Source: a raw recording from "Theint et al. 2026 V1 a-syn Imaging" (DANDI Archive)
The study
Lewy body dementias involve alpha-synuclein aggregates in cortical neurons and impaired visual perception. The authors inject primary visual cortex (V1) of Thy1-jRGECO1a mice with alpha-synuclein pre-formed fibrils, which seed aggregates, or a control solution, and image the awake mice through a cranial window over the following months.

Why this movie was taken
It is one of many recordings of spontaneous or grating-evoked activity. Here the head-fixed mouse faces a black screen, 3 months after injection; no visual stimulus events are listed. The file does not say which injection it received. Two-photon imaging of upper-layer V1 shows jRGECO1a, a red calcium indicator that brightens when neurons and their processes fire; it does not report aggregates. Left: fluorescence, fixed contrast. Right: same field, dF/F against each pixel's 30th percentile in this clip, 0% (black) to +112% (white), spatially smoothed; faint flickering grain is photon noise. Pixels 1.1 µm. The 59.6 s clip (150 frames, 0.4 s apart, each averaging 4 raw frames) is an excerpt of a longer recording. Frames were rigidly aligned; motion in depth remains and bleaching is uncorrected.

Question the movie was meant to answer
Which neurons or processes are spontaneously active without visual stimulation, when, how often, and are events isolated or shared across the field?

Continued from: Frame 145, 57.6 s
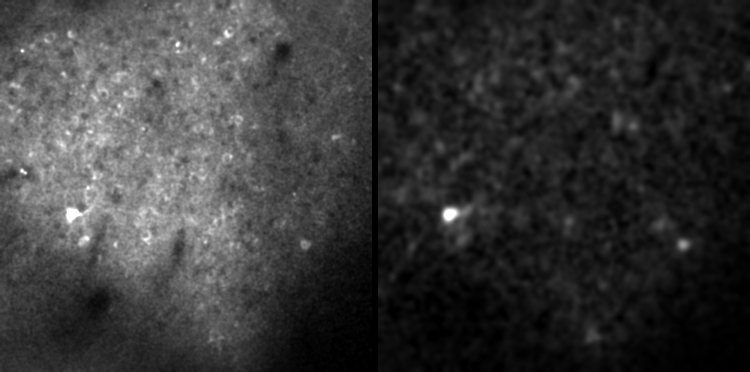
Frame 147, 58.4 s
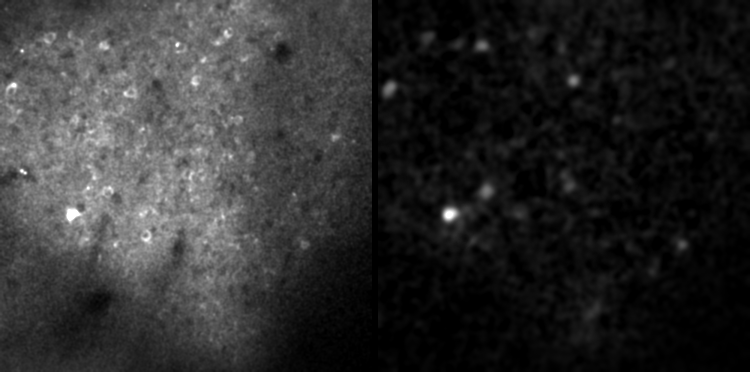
The upper cell of the familiar pair keeps its calcium high while the field-wide event fades around it and a loose set of weaker neurons appears. Its soma stays at the top of the dF/F scale through 58.0 s, and the saturated part only begins to shrink by 58.4 s, so it probably fired for longer than a single brief burst, although saturation hides the peak. Its presumed proximal dendrite loses about half its signal by 58.0 s, before the soma shows any fall. A thin process clears calcium faster because of its high surface-to-volume ratio.

The lower cell never joins, though its faint ring is still in the plane, so its silence is probably real. The soma across the field holds its signal, then dims. One distant soma strengthens at 58.0 s and persists; by 58.4 s several others, including one beside the upper cell and one at the field's edge, are weakly to moderately elevated.

The neuropil falls from about 14% to 10% and then 6% above baseline as these cells appear. Static structures hold their contrast, so the cells are probably firing late in the event, as at 28.4 s, rather than drifting into focus. The recruitment remains scattered, with no ordered spread.

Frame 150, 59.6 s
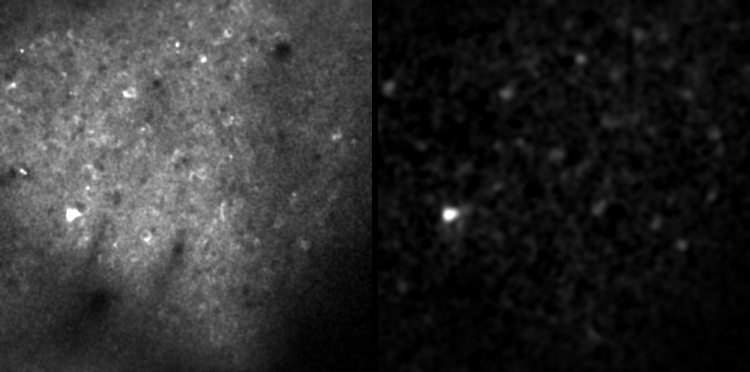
The upper cell of the familiar pair keeps its calcium high to the end of the clip, while its weaker companions turn over around it. It has stayed at the top of the dF/F scale since 57.6 s, outlasting its earlier joint bursts. With an indicator that halves in under 0.2 s in such mice [PMC6181368], this means it probably keeps firing. Its apparent shrinkage at 58.4 s was therefore not the start of a decay. A faint extension is slightly stronger beside it at 59.6 s, perhaps renewed dendritic calcium. The lower cell shows no clear signal.

The neuron at the field's edge peaks around 59.2 s, then falls sharply, while a ring-shaped soma rises modestly. The soma beside the upper cell fades by 59.2 s, probably through calcium clearance. The neuropil stays 5 to 7% above baseline to the last frame, whereas it had nearly returned to baseline within two seconds of the 28.0 and 34.8 s events, so some diffuse drive probably continues.

Across the clip, somatic activity is sparse and recurrent, in single cells or small, changing groups. A few times it coincides with an abrupt rise of the whole neuropil, a field-wide event that most somata do not visibly join.

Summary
In this awake V1, pyramidal neurons fire sparse spontaneous bursts on top of occasional field-wide rises of the neuropil. Spikes admit calcium, jRGECO1a brightens, and the signal fades within a frame or two once firing stops. The clip opens with two neighbouring somata bright and the neuropil about 14% above baseline, falling within 0.8 s. A weaker neuropil rise follows at 2.4 to 3.2 s. Until 11 s the lower pair cell and a distant cell burst repeatedly, mostly together; about ten scattered cells are up at 15.2 s, and a few keep re-firing through 27 s. At 28.0 and 34.8 s the whole neuropil jumps to 13 to 14% in one frame as the pair and the distant soma burst, then fades in one to two seconds. Smaller rises come at 36.8 and 47.6 s. The pair bursts again at 49.2 to 49.6 s with little neuropil change. At 57.6 s the neuropil jumps to 14% again, but only the upper pair cell fires hard, and it stays bright to the end. No ordered spread is seen, which fits common recurrent or arousal-related input, although neither was measured. Static puncta hold their contrast throughout, so depth motion is slight and does not explain these events.

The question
Largely answered for this minute. Scattered somata are spontaneously active, led by the neighbouring pair, a distant cell and one near the top of the field; processes brighten occasionally. Some events are isolated (30.4 s) or involve one strong cell (21.2 s). Others are shared by a few separated cells (5.2, 33.6, 40.4, 49.2 s) or, weakly, by about ten (15.2 s). Three abrupt events are seen across the whole field (28.0, 34.8, 57.6 s), with the fading end of another at 0.0 s and weaker ones at 2.8, 36.8 and 47.6 s; they are carried by dendrites and axons while most somata stay dim. The busiest cell, the lower of the pair, starts a burst roughly every 1 to 3 s, with gaps up to about 8 s; others are rarer. Spikes are not resolved, nor is firing order within 0.4 s. The movie cannot say whether alpha-synuclein matters.

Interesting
1. The same few neurons switch on together more often than chance. The two pair cells share about a dozen burst onsets in the minute, against about three when one trace is shifted in time; the lower cell and the distant soma share eight, against about two. Yet each also fires alone. They may share input. Sure of the pattern, unsure of the cause. Test: repeat on the full recording with pupil and running records.

2. The field-wide neuropil rise and somatic firing come apart. Rises of similar size at 28.0, 34.8 and 57.6 s recruit different somata, and the 49.6 s pair burst has almost no neuropil rise. In other V1 recordings neuropil is likewise far more coherent than cells [PMC5519560]. Sure of the event, unsure of its source. Test: image thalamic and neuromodulatory axons with running and pupil records.

3. The extension beside the upper cell brightens with its soma at 28.0, 34.8 and 57.6 s and loses about half its signal one frame later at 35.2 and 58.0 s. It is probably a proximal dendrite invaded by back-propagating spikes. Moderately sure it is a dendrite, less sure of the kinetics. Test: fast multi-plane imaging with sparse structural labelling.

4. Small puncta, including one in the upper pair cell, stay bright throughout and do not follow the neuropil. They are probably indicator trapped in lysosomes, as reported for jRGECO1a in viral and Thy1 mice [PMC4846379, PMC6181368], or lipofuscin. They should not be read as aggregates. Sure they persist, unsure of identity. Test: spectral imaging, then LAMP1 and phospho-synuclein staining.

